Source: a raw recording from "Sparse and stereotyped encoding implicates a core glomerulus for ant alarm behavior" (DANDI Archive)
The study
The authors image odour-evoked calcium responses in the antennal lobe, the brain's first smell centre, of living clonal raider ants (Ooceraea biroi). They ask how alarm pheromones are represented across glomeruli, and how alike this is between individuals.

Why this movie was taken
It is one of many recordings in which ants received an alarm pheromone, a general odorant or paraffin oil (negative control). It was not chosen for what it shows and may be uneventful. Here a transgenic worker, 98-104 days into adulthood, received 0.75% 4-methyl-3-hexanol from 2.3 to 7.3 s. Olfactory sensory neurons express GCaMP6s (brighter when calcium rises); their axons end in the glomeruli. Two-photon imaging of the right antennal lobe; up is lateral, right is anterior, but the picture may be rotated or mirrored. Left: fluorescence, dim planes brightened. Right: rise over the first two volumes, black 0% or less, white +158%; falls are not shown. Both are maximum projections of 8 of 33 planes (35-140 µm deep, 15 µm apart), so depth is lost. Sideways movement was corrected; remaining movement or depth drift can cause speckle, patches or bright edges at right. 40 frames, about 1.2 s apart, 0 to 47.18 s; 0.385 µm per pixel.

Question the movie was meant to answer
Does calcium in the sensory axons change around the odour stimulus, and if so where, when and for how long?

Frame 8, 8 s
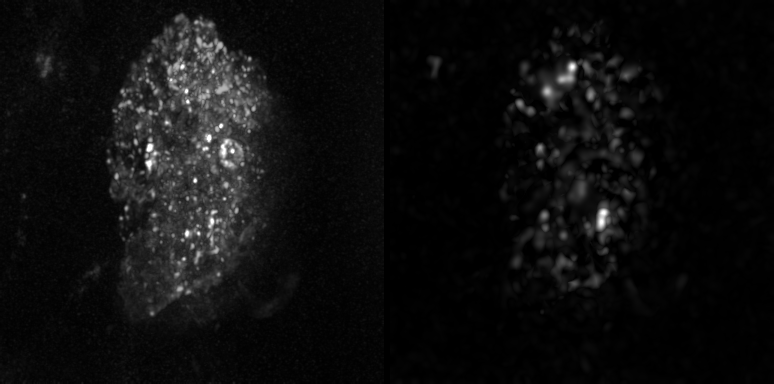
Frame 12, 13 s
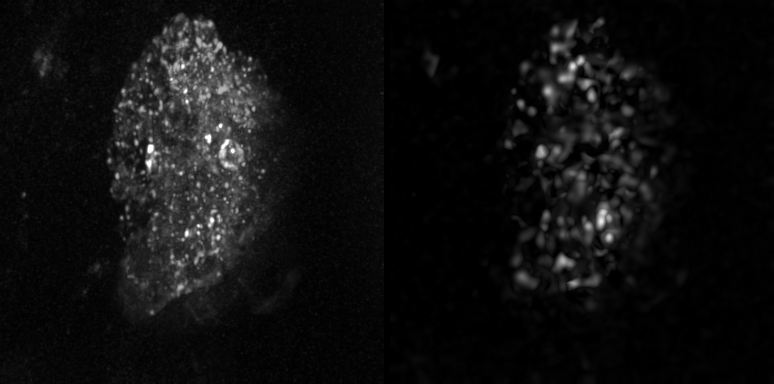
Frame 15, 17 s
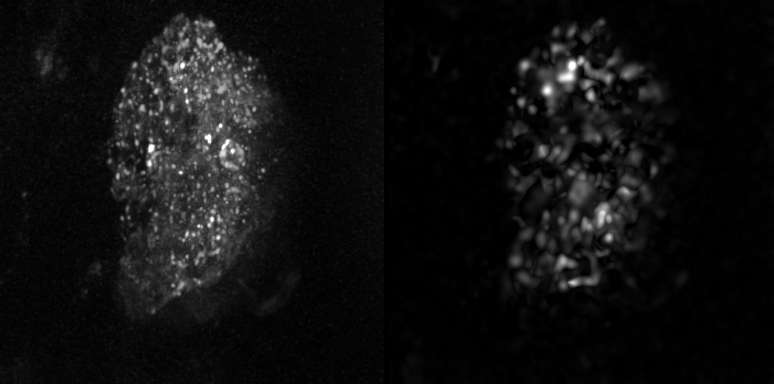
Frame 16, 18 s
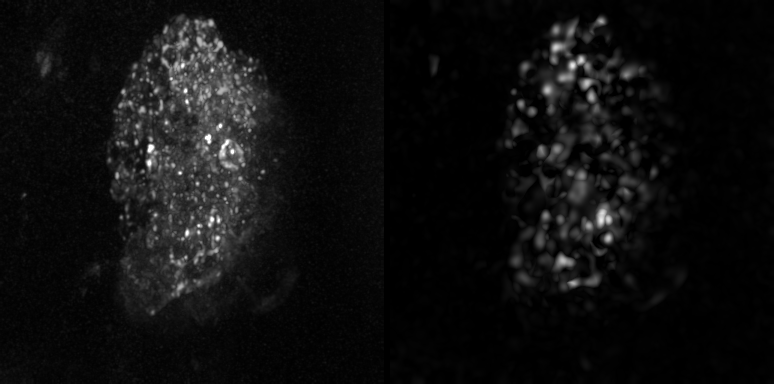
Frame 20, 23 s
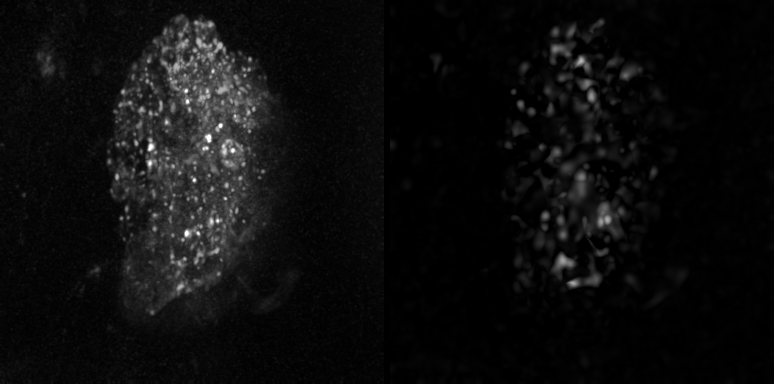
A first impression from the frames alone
One very small set of sensory terminals has an odour-like rise and decay. Seen: a narrow structure is flat until 7 s, brightens at 8 s, peaks at 10 s, fades over about ten seconds and is near rest by 23 s. The ring beside it does not share this course, and later lobe-wide flares (24 to 25 and 41 to 47 s) barely revive it. Established: in other recordings from this series, clear responses begin at 7 to 8.5 s, and GCaMP6s decays over seconds. Inference: this is sparse odour input. Its size, smaller than the neighbouring glomerulus, suggests that the sampled planes cut only part of a glomerulus or an entering axon branch, so the true response may be larger in unsampled planes.

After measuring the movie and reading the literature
A tiny smell-nerve patch brightens after faint odour
In two of two recordings of one live ant given a very dilute alarm-type odour, the same speck of smell-nerve endings about 3 by 2 micrometres across brightened just after the puff and faded over the next ten to fifteen seconds, but no odour-free puff was available to show that the odour itself was the cause.

Three tests are missing: an odour-free puff, all 33 planes, and a second ant that can be registered. What follows is one structure in one ant, in two of two trials with the same odour and dose.

Clonal raider ants represent alarm compounds in few glomeruli. Here the dose is low and most flicker in the movie is drift. One patch stands out. Just above the ringed glomerulus, about 3.4 by 2.1 µm of axon is flat until 7.3 s, steps up at 8.5 s, holds at 1.57-1.66 times its resting ratio to the surround until 13.3 s, and is at 1.15 by 23 s. The ring does not follow, and later flares leave the patch at 1.00-1.14. The reader's description holds, with a plateau in place of a peak.

The same ant's second trial is the strongest evidence. Registration puts the patch at (233,125); the largest onset step in the lobe was found blind at (234,127), reaching 1.40-1.45. Under another contrast it ranks third, and a second, weaker step follows there at about frames 17-21. I earlier leaned on agreement between the two step maps; a time null shows that other windows agree as well, so I drop it.

Could movement or image-making produce it? A maximum projection hides dim rises and can show one plane in place of another, and each plane was shifted separately. In the main movie, no point within 4 px was ever as bright in quiet frames, so small shifts cannot make the patch; ring tissue 6 px away could, and in the repeat 4 px is enough. Measured local shifts are below 1 px at onset, and the surrounding image does not change then. A depth movement locked to the puff, or an error in one plane, remains possible. No averaging over trials was used.

Odour specificity is inferred. With 12% 4-methyl-3-heptanol the mapped place shows no onset step, but rises slowly later and is less well registered. The three other ants do not bear on the question.

The likeliest reading is weak odour input to a thinly cut glomerulus or entering branch. Its identity is untested. The source paper could not be opened; its title claims sparse coding. The nearest paper opened, PMC11265976, describes sparse responses in a few whole glomeruli at higher doses. What is left as new is a small low-dose example.

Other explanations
1. Movement, depth shift or a one-plane registration error (about 15%). For: the movie drifts, bright ring tissue lies within 6 px, one neighbouring ring-tip box fluctuates between 111 and 148, and planes were shifted separately before projection. Against: onset-locked twice at one place, stable centroids of three neighbours (within about 1 px), no local correlation dip. A puff-locked depth movement is not excluded.
2. Air puff, valve or solvent response (about 8%). For: no blank here. Against, weakly: no onset step at the mapped place with 12% 4-methyl-3-heptanol under the same valve timing, but a slow later rise and poorer registration.
3. Spontaneous activity or chance (about 2%). For: a second step in the repeat at frames 17-21; coincident top peaks also occur at 6 window pairs away from onset, out of 1,156, against 4 at onset. Against: same latency and place in 2 of 2 trials.

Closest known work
PMC11265976 (opened), nearest opened: same species, line, laboratory and method; sparse alarm-pheromone responses in PGb, PGa and G1-G4, 5 s odour, 3% and 48%. Same: sparse rise in sensory axons. Differs: whole glomeruli, higher doses; 4-methyl-3-hexanol found only in the reagent table in the passages read. Left as new: only a small 0.75% case in one ant.
PMC10334690 (not openable): the source paper.
PMC9941220 (opened): behaviour and chemistry; no match for antennal lobe or glomeruli in the text.
PMC13733831 (abstract only): spontaneous sensory neuron activity in pupae.
PMC2841603 (not opened, listed): odour imaging in Camponotus.

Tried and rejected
- Step-map correlation between trials: rejected as evidence after a time null (8 of 1,131 pairs at least as high).
- Cluster search as a general detector: in rec_15993255 it finds 2 clusters at onset but misses the big slow glomerulus, whose late signal fails the criterion; in the moving movie rec_15993717 it finds 6 at onset and also clusters in sham windows. It is not specific by itself.
- Medial cluster at (213,212): rises before frame 8, pre-stimulus SD 0.18 and never settles; not counted.
- Second spot (236,112): 1.04 here after normalisation, 1.21 in the repeat; not counted.
- 12% trial hotspot (188,245), ratio up to 1.96, absent at mapped places in both hexanol trials.
- Identity with the 48% glomerulus in another ant: not registrable (NCC 0.55).

